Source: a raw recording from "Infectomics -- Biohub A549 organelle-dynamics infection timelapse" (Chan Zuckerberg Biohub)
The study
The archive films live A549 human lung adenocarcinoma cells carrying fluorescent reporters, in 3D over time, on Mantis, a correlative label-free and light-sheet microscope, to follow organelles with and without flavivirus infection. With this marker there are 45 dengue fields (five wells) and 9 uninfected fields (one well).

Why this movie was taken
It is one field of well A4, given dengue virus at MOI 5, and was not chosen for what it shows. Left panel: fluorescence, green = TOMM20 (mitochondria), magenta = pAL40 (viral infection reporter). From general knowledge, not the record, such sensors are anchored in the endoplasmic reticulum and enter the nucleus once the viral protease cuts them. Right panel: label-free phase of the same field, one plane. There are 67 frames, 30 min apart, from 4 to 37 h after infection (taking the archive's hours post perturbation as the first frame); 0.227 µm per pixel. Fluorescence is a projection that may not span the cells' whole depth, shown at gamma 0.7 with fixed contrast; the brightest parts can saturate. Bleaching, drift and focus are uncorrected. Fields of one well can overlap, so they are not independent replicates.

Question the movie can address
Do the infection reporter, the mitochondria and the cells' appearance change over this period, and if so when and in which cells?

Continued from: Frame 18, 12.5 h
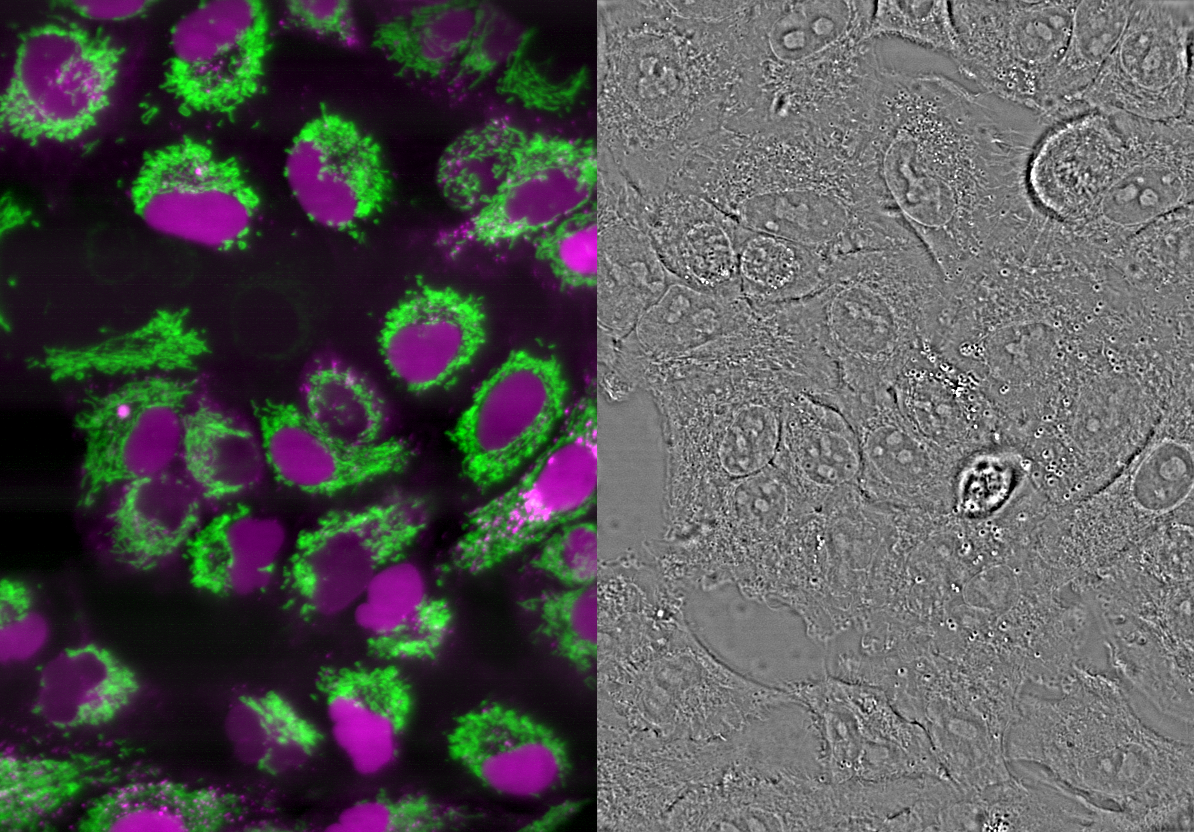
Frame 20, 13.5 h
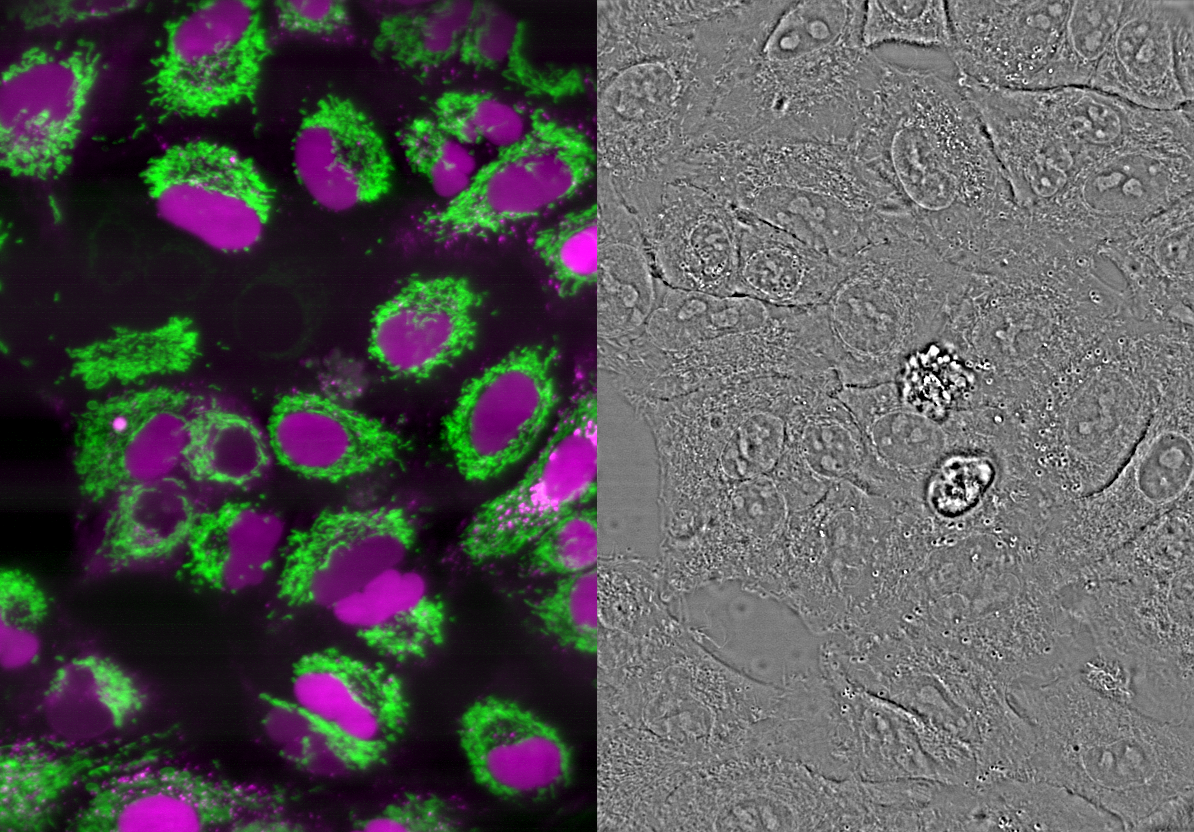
The surviving daughter of the central division now dies too, probably by apoptosis. Its mitochondria still ring a dim nucleus at 12.5 h, the ring tightens by 13.0 h, and by 13.5 h the cell is a refractile, blebbed cluster with almost no TOMM20 or pAL40. Two sisters dying about 3.5 h apart, neither with a bright nucleus, may point to something inherited from the mother or a faulty mitosis, although infection without a sensor response remains possible. The neighbour that had curved around it becomes oval as the dying cell shrinks away, its mitochondria encircling its nucleus.

The mitotic cell below the upper gap divides by 13.0 h, its daughters blebbing at their outer ends, and flattens by 13.5 h. Both new nuclei refill with pAL40 within about 30 min. A soluble, import-competent pool probably survived mitosis and re-entered, as expected of reporter already cut from its anchor, so the refilling itself need not reflect new cleavage. Spreading cells nearly close the upper gap.

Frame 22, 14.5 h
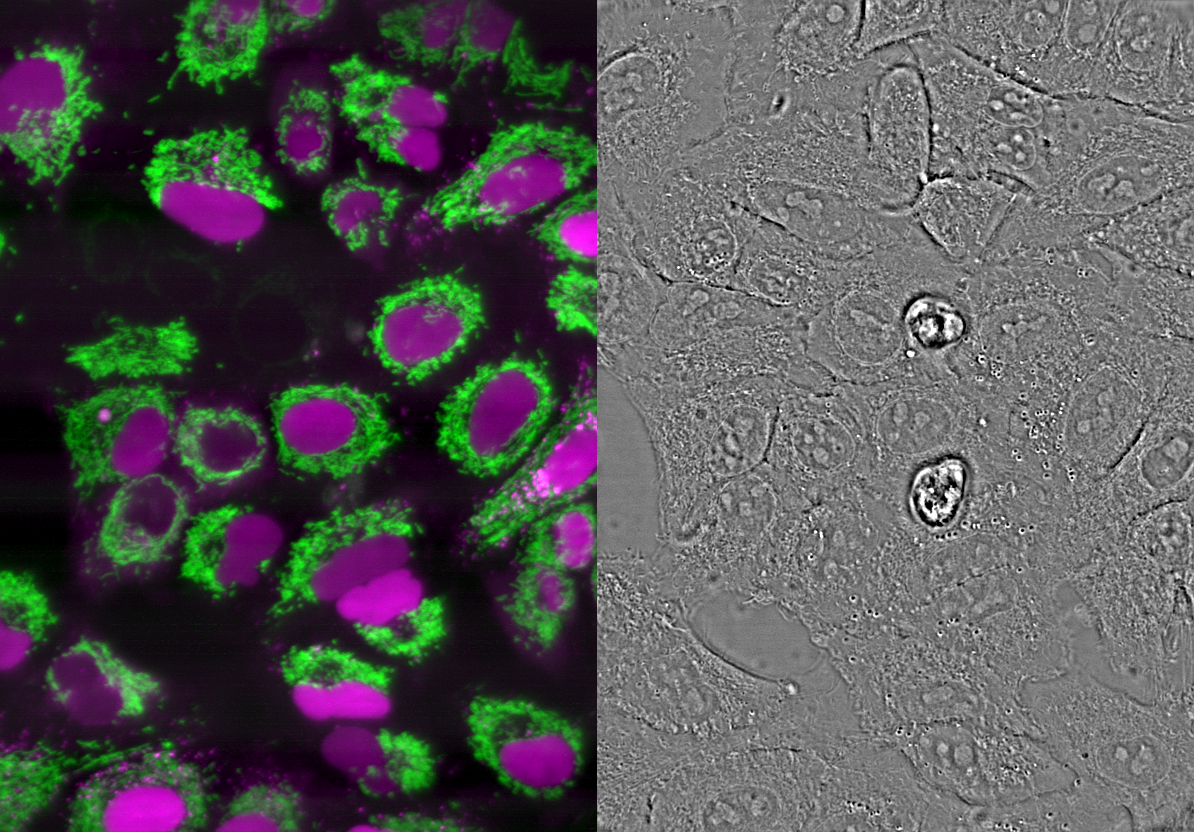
A second cell with a pAL40-filled nucleus completes mitosis, again showing that nuclear reporter does not mark arrest. Beside the previous daughters below the upper gap, this cell is in interphase at 13.5 h. By 14.0 h its cytoplasm has drawn in, its mitochondria are scattered short pieces and its nuclear signal has dispersed, as expected after envelope breakdown. By 14.5 h it is two daughters, each with mitochondria around a newly refilled nucleus. These are dimmer than the mother's, probably because import is incomplete. Refilling within 30 min again fits re-import of a soluble pool rather than new cleavage.

The earlier pair's nuclei stay filled as the cells move together. Other nuclei show no clear further gain, and two left-central cells remain dim.

The second dead sister condenses from blebs at 14.0 h to a compact remnant. The right lower gap visibly reopens by 14.0 h, probably through lamella retraction, so its near-closure was not stable.

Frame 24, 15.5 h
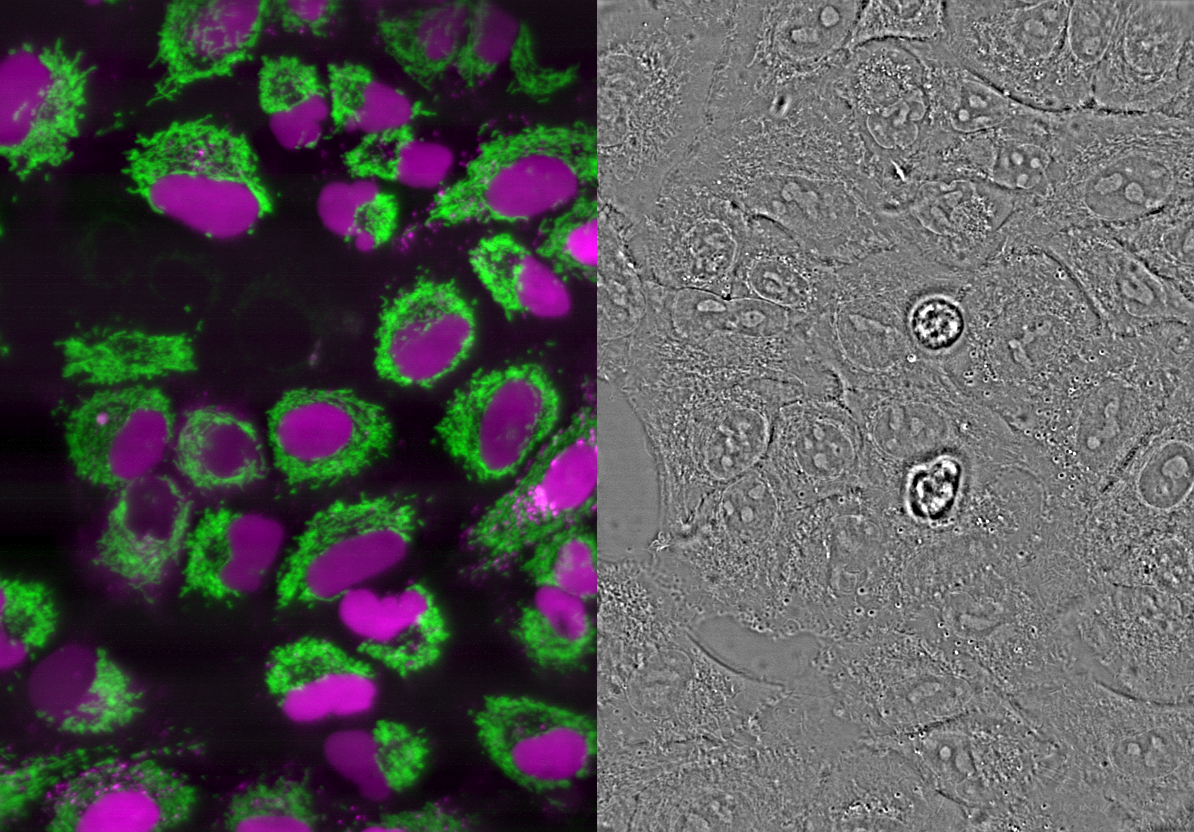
The newest daughters above the central remnants complete their return to interphase, and both nuclei keep filling with pAL40. Dim and overlain by short mitochondria at 14.5 h, they are clearly brighter by 15.0 h and near the earlier pair's level by 15.5 h. This supports incomplete import as the reason they were dim, although mitochondria also move off the nuclei to one side and expose signal. Re-import of a surviving soluble pool explains this without new cleavage. The earlier daughters move apart.

In the lower daughter, the nucleus is lobed around its compact mitochondrial cluster, and the bright nucleus beside the left lower gap also bends around mitochondria. The centrosomal region probably indents both nuclei. Kidney-shaped nuclei are reported in Zika infection (PMC7354628), and most nuclei in the uninfected fields are oval, so infection may contribute, but this is not settled here.

Of the two dim left-central cells, the one inside the mitochondrial ring begins to fill: its nucleus gains about a third between 14.5 and 15.5 h while its cytoplasm does not brighten. Its lower neighbour stays dim, and other nuclei are largely steady. Spreading cells cover the right lower gap again by 15.0 h and narrow the left one to a slit, so the earlier retraction was temporary.

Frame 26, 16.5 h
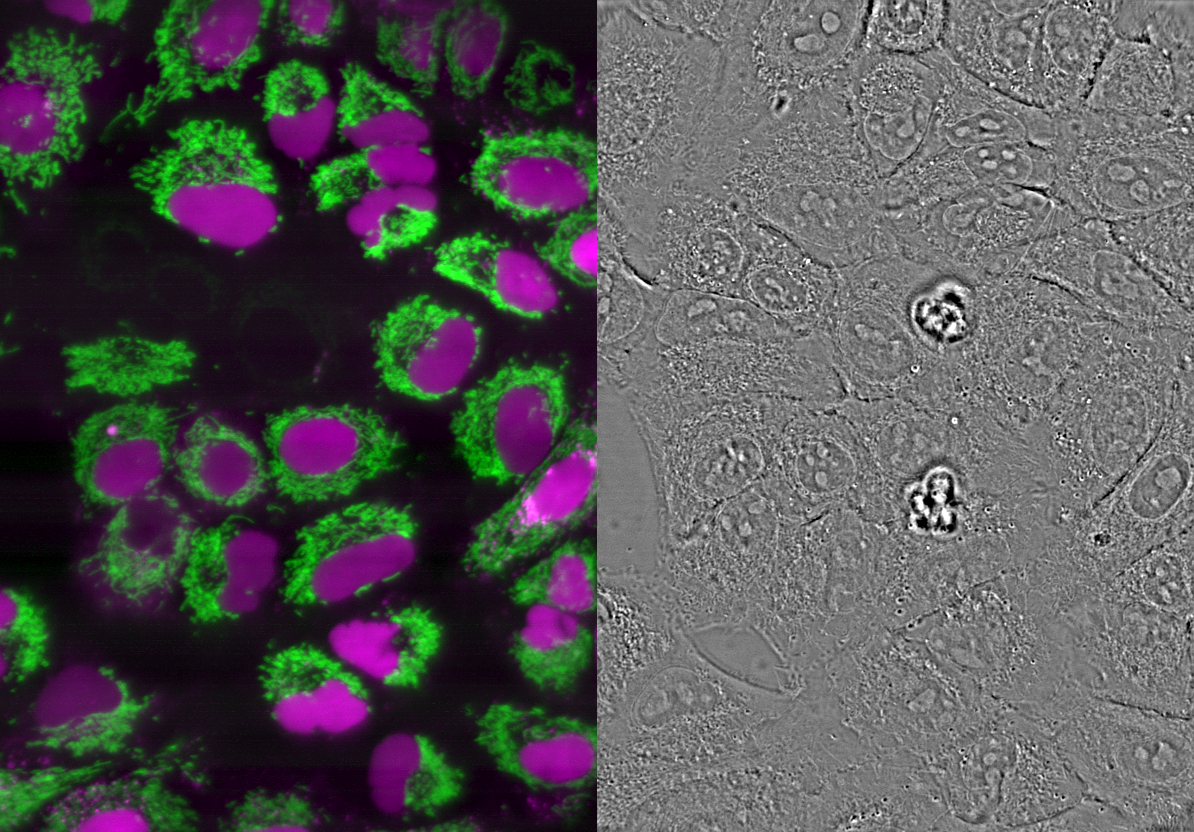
The clearest reporter change is in one of the two dim left-central cells. The nucleus inside the mitochondrial ring is about 40% brighter in pAL40 than at 15.5 h without dividing, while its lower neighbour stays dim. The gain shows between the mitochondria and the ring persists, so exposure does not explain it; a late-starting viral protease is the best reading, as uninfected nuclei do not fill. Adjacent cells can therefore begin hours apart. Other nuclei show no consistent gain, and their mitochondria remain dense networks, with no general collapse or fragmentation.

At the upper-right edge, a cell draws in at 16.0 h, its mitochondria turning dim and short. By 16.5 h they surround a centre nearly free of pAL40. This may be mitotic entry, but no plate or daughters are visible, so transient contraction is equally possible.

Both dead sisters, compact at 15.5 h, become lobed clusters by 16.5 h, probably passive breakup into apoptotic bodies. In the elongated right-hand cell, pAL40 puncta gather beside the nucleus as the cell narrows, so transport and shape may both contribute. The left lower gap shrinks to a lens as its neighbours spread.

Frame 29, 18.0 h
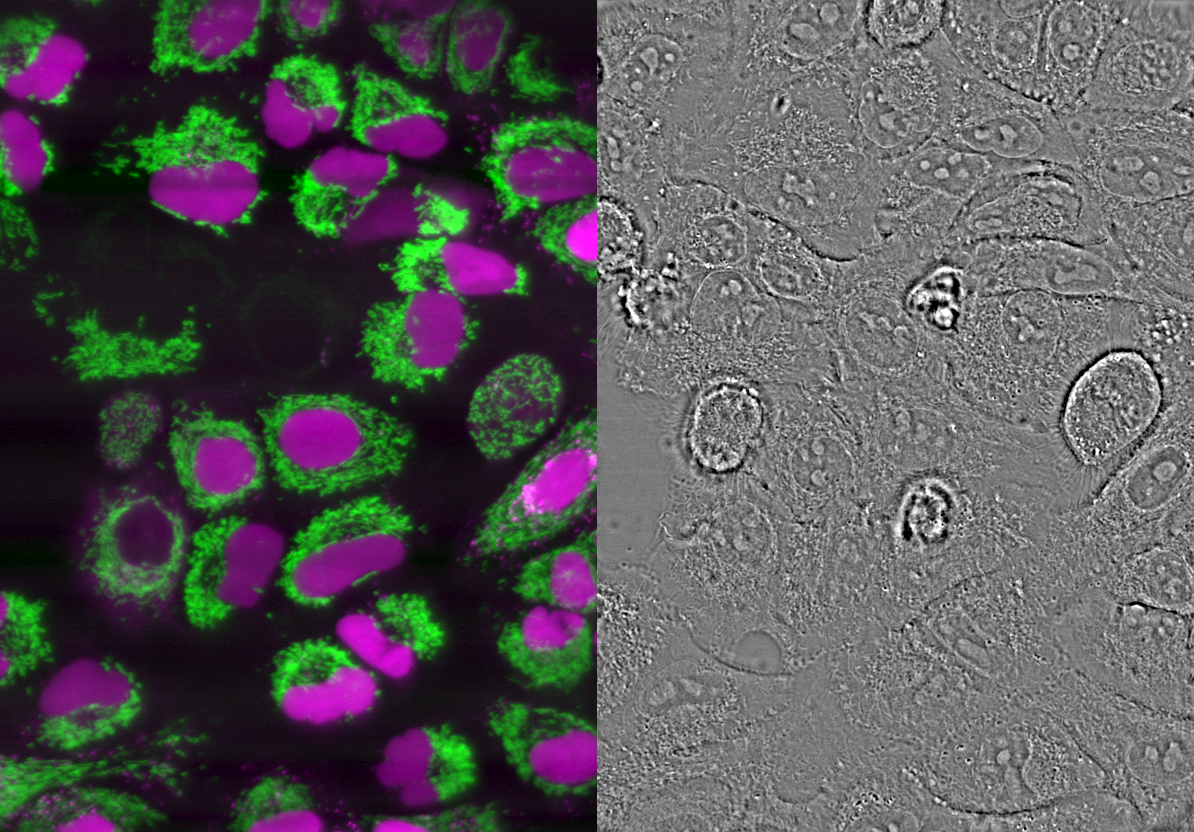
Three cells with pAL40-filled nuclei enter mitosis, so nuclear reporter still does not mark a cell-cycle block. At the upper-left edge, a spread cell rounds on retraction fibres by 17.0 h, and by 17.5 h two daughters have refilled nuclei, again fitting re-import of a soluble pool. The left-central cell carrying a bright punctum draws in and loses its filled nucleus by 17.5 h, then rounds by 18.0 h. One neighbour right of centre, filled since about 9.5 h, is a sphere of scattered mitochondria by 18.0 h.

The lobed lower daughter near the upper remnant behaves differently: its nuclear pAL40 abruptly dims and spreads by 18.0 h while its mitochondria clump. Having divided by 14.5 h, it is unlikely to be in mitosis again; nuclear-envelope rupture or early death is possible, as is lifting out of focus.

The ringed left-central nucleus nearly doubles in pAL40 between 16.5 and 18.0 h, while its lower neighbour stays dim, so its late release is continuing. At the left edge, a refractile, blebbed mass with no matching labelled cell appears by 18.0 h, probably the remains of an unlabelled cell; whether it died in place or drifted in is unclear. The upper-right contraction was probably not mitosis, as one interphase nucleus persists.

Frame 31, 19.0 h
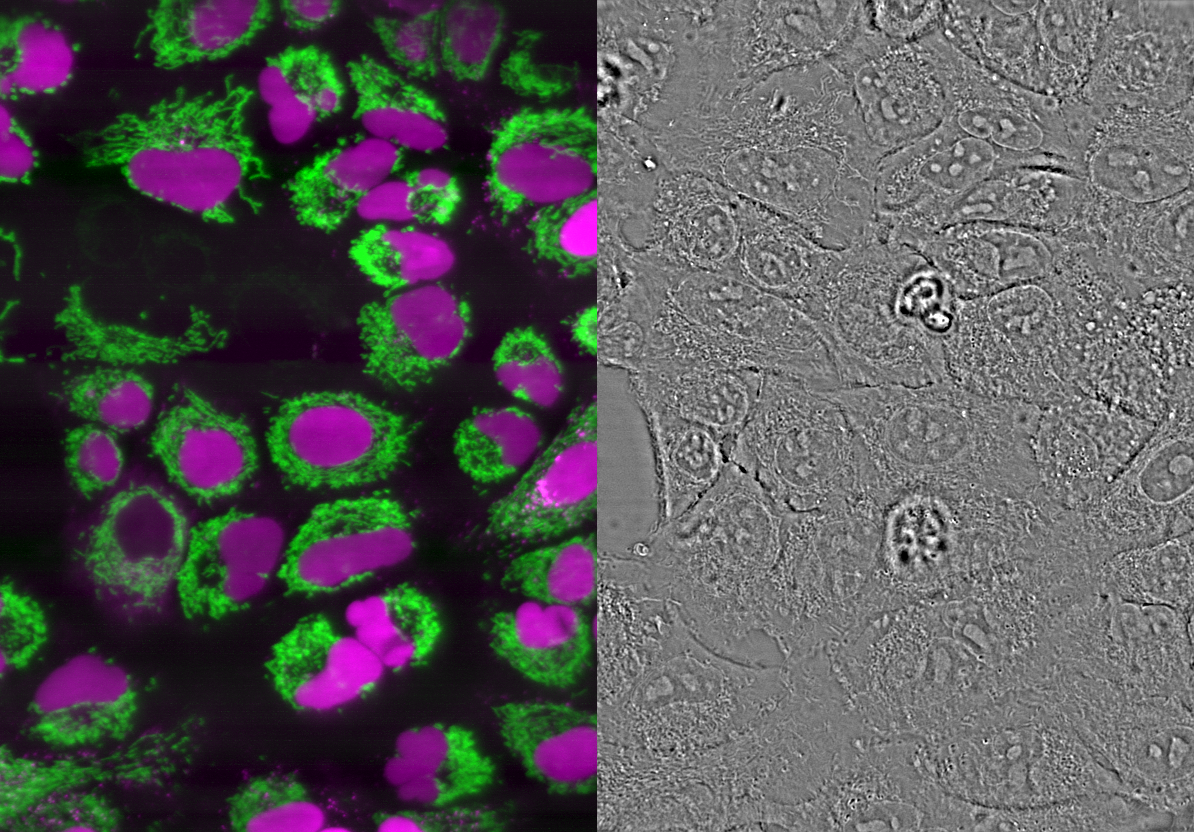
The lobed lower daughter near the upper remnant recovers, which argues against the early death I raised. Its pAL40, spread through the cell at 18.0 h, is partly back in the nucleus by 18.5 h and sharply confined there by 19.0 h, as its mitochondria loosen from a clump into a ring beside it. Transient nuclear-envelope rupture with resealing and re-import best fits this, though focus could contribute. In other cells, ESCRT-III repairs such ruptures. No infection is needed to explain it.

Both rounded cells have divided by 18.5 h, confirming mitosis. All four daughters flatten, regain mitochondrial networks and refill their nuclei further by 19.0 h, as expected from soluble-reporter import.

In the large upper-left cell, mitochondria extend into longer threads while the nucleus becomes indented beside a pAL40 punctum, again suggesting local deformation by the centrosomal region. The ringed left-central nucleus stays filled and its lower neighbour dim; no new reporter activation is evident.

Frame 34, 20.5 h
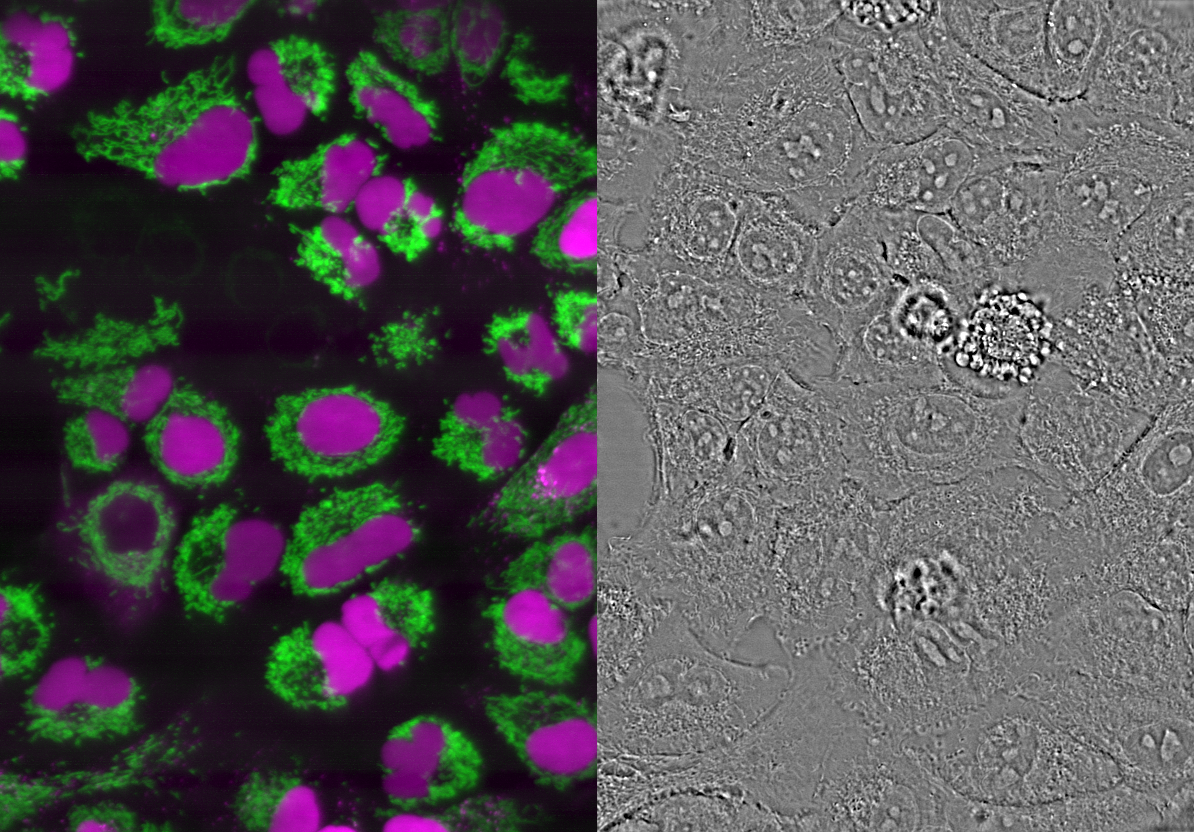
A cell whose nucleus was filled with pAL40 abruptly collapses beside the upper apoptotic remnant, probably by apoptosis. It is the upper of the two neighbours right of centre whose nuclei began to rise after 8 h. At 20.0 h it is still spread, with a dense mitochondrial network around an intact nucleus. By 20.5 h it is a refractile, beaded mass with sparse TOMM20 fragments and no visible nuclear pAL40. Mitotic cells here also lose filled nuclei, but this heavy blebbing and signal loss better match the two earlier deaths, although rising out of the projection could dim both markers. If confirmed, it is the first tracked death here with nuclear reporter beforehand, about 12 h after its rise began; one case cannot link it to dengue.

Division continues. An almost unlabelled neighbour on the remnant's other side rounds at 19.5 h, and two nuclei in flattened cells there by 20.5 h suggest it divided. At the lower edge, a labelled cell rounds at 19.5 h and by 20.0 h is two rounded bodies, at least one already refilling its nucleus with pAL40.

One right-hand nucleus becomes lobed as mitochondria press between its lobes, with no brightening. The dim left-central nucleus stays dim while its mitochondria tighten into a narrower ring; no new reporter activation is evident.

